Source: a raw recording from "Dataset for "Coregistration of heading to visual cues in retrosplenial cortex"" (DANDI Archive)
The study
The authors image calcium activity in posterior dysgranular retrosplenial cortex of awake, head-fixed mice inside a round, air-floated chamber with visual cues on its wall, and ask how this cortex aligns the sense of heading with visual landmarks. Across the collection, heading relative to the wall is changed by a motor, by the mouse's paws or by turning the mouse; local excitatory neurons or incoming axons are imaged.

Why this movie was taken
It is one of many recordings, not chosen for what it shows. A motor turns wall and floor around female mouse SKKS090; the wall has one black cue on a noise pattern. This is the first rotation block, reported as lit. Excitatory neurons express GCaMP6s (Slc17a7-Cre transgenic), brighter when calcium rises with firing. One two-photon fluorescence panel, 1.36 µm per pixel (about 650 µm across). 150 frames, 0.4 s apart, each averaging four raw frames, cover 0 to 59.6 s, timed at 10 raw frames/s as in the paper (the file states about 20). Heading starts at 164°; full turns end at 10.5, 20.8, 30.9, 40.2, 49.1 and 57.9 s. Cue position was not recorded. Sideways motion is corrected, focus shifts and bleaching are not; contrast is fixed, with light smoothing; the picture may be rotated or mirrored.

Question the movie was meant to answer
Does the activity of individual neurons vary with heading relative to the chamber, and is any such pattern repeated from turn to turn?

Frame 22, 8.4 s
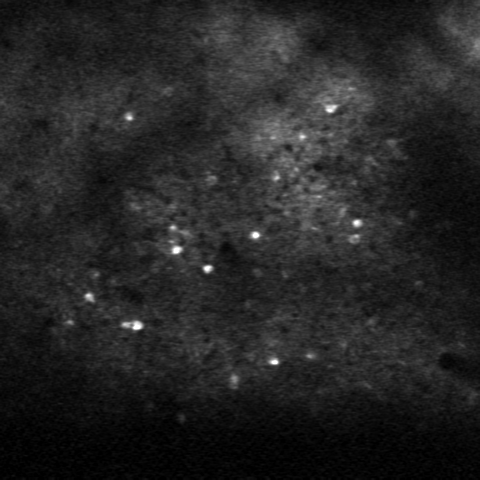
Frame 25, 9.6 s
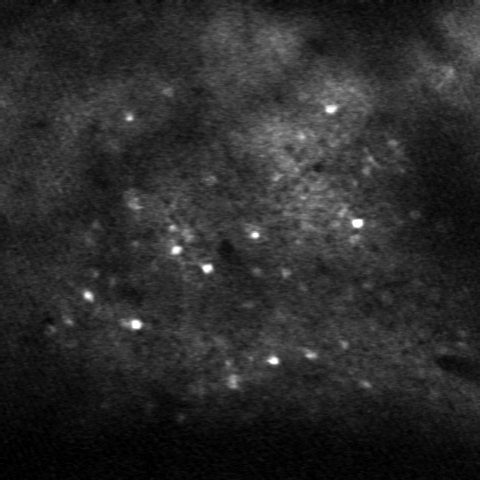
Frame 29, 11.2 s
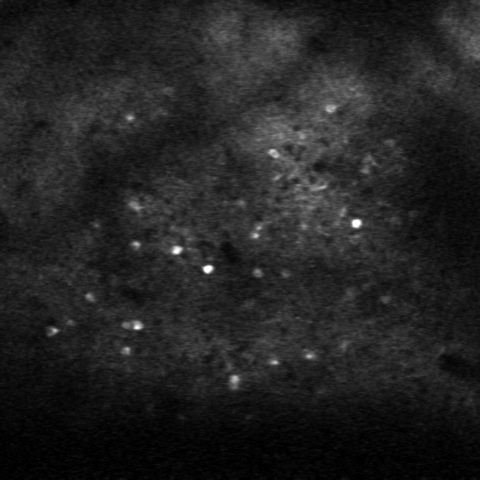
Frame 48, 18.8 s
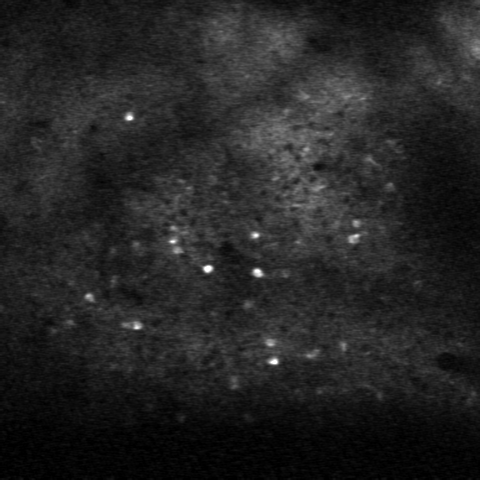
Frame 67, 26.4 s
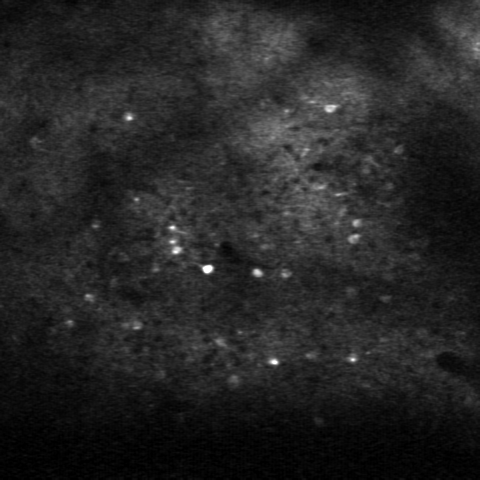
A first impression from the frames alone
Depth may follow a sawtooth: slow slide between surges, reset at each surge. Seen: the compact soma is dim at 8.4 s and bright at 9.6 s; dim from 15.2 to 27.2 s and bright at 27.6 s; slightly weaker by 37.2 s and full at 38.0 s; weaker at 45.6 s and full at 47.6 s; weaker at 54.4 s and full at 56.4 s. Its ring-like neighbour is clearest in several of the dim phases. All five surges therefore restore the same soma, and it runs down in between. The notes describe single exchanges and snap-backs, not this recurring direction. Inference: the brain relaxes slowly while the mouse is quiet, and a brief bout of movement or muscle tone resets it as the population is aroused. Known: brain position shifts with body movement in head-fixed mice. The rival reading is that this neuron simply fires in every surge and its calcium decays. Slow decline over several seconds and the neighbour's opposite change favour depth, but saturation limits the test.

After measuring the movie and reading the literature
Bright neuron's sawtooth is probably calcium, not focus
A bright neuron jumps in brightness at all five bursts of population activity and fades between them, but the unlabelled gaps around it show no matching step repeated at all five, so firing followed by slow calcium decay is more likely than a brain that slides in depth and is reset; a small depth drift was not ruled out.

The lead proposed that the imaged brain slides in depth while the mouse is quiet and snaps back at each population surge. The direct test, axial position against a z-stack or structural marker with movement recorded, cannot be run here, so the verdict rests on indirect measures.

The brightness pattern is largely real. The compact soma jumps at five of five surges and fades in between, and its ring-like neighbour is anticorrelated with it (r = -0.79). Three of its eight up-steps come without a surge, and in a second recording of the field three of six do. Core pixels saturate at the peaks, so plateaus and early decay are clipped.

Does the tissue move with it? Dark gaps left by unlabelled cells and vessels should change if the plane is reset. Their contrast shows no step repeated across the five surges; the only large one, at 9.6 s, belongs to a brief loss of sharpness. A texture index steps clearly at one surge of five (27.6 s). Simply counting gaps that remain dark was uninformative, since they also survive known disturbances, and that argument is withdrawn.

The cells also speak for calcium. In the seven onset frames tested, 77 single-frame jumps were upward and none downward; falls follow about a second later. In two later brief disturbances, perhaps shifts of plane, jumps go both ways. After the 27.6 s surge the ring cell decays with a time constant near 1.2 s. During the fade the compact soma keeps nearly the same shape and position over a 2.4-fold range.

Several measurements go the other way. Between surges the compact soma follows the texture index (r = 0.61) and not mean brightness (-0.46). At 28.0 s the gap pattern is altered about as much as in some brief disturbances. Gaps defined after that surge are fainter before it. The fade is slow for this indicator. A small depth drift, or one shift near 27.6 s, therefore remains possible.

I judge firing and calcium decay the main cause at about 80%, a depth sawtooth at about 7%. Firing, movement and depth were not measured. The ring cell's timing may partly reflect heading (one cell, p = 0.02). Averaging four raw frames limits timing to 0.4 s and could blur fast motion.

The nearest paper opened, PMC7318612, already documents movement-related plane shifts with opposite changes in neighbouring boutons. Only the slow slide with resets would be new, and it is not supported here. The passages read in the source paper describe sideways registration only.

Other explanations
1. DEPTH SAWTOOTH as the main cause (about 7%). For: opposite changes of two adjacent cells; post-surge textures resemble each other (0.89-0.91) more than the 15-27 s phase (0.68-0.73); the items under AGAINST. Against: no gap-contrast step repeated across 5 surges, texture step clear in 1 of 5, one-way jumps, profile constant during the fade, weak consistency of cell trends across quiet intervals (slope rank correlations 0.09-0.35; slope against next step 0.08 to -0.28).

2. SMALL DEPTH DRIFT on top of calcium (about 25%). Not excluded: the gap measure was calibrated with synthetic blur and blending, not a known axial shift. A single change around 27.6 s is the best candidate.

3. HEADING-LINKED FIRING of the ring cell (about 40% as part of the timing). Mean is 900-1000 at 0-90° against 390-530 at 180-300°; circular-shift p = 0.02, 1 cell, 6 turns, uneven between turns. Surge onsets lie at 36-137° here (4 detected onsets, R = 0.82, p about 0.07) but 158-260° in 649, so no common heading is established.

4. DISPLAY AND PROCESSING. Saturation makes flat tops, not troughs or jumps. Averaging 4 raw frames limits onset timing to 0.4 s, can blur motion and can hide a faster exchange. Rigid correction leaves focus shifts. The lattice pattern affects about 3-5 s and the last second. Bleaching cannot explain recoveries.

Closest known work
Nearest opened: PMC7318612 (Ryan et al. 2020, J Physiol; passages). In mouse V1, running moves the plane by microns so that one ROI dims while another brightens; corrected with a vessel reference volume. Same: awake head-fixed mouse, opposite changes in neighbours as a sign of z-motion. Differs: sub-micron boutons, structural marker, measured running; no slow slide with resets in the passages read. What would be left as new is only the slow slide with resets, and it is not established here.

PMC10082791 (source; opened by passages): heading tuning in this preparation; no depth analysis found.

PMC8060029 and PMC10238096 (abstracts only, not opened): GCaMP6 signal against spikes; arousal-linked neuromodulatory axons.

Searches for body-driven brain motion returned nothing relevant in this index.

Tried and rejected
- "80 of 80 gaps remain dark" is withdrawn as evidence: in single frames 96-100% of gaps also stay dark during the brief disturbances, and 94% survive a 50% blend. The graded contrast is used instead.
- First ROI coordinates were misplaced; all values come from a check onward.
- Frame and phase texture correlations cluster the post-surge phases; they mix plane with neuropil activity and cannot decide alone.
- The brief disturbances are not proven axial; uncorrected fast motion averaged over 4 raw frames would also blur gaps. The one at 9.6 s shows no mixed exchange of cells (2 up, 1 down).
- Lateral shifts between phases are at most 0.2 px.
- 649 could not serve as a second depth: its gaps match (-0.29 against -0.32).
- The compact-cell heading p value was not relied on: clipped, slow trace.

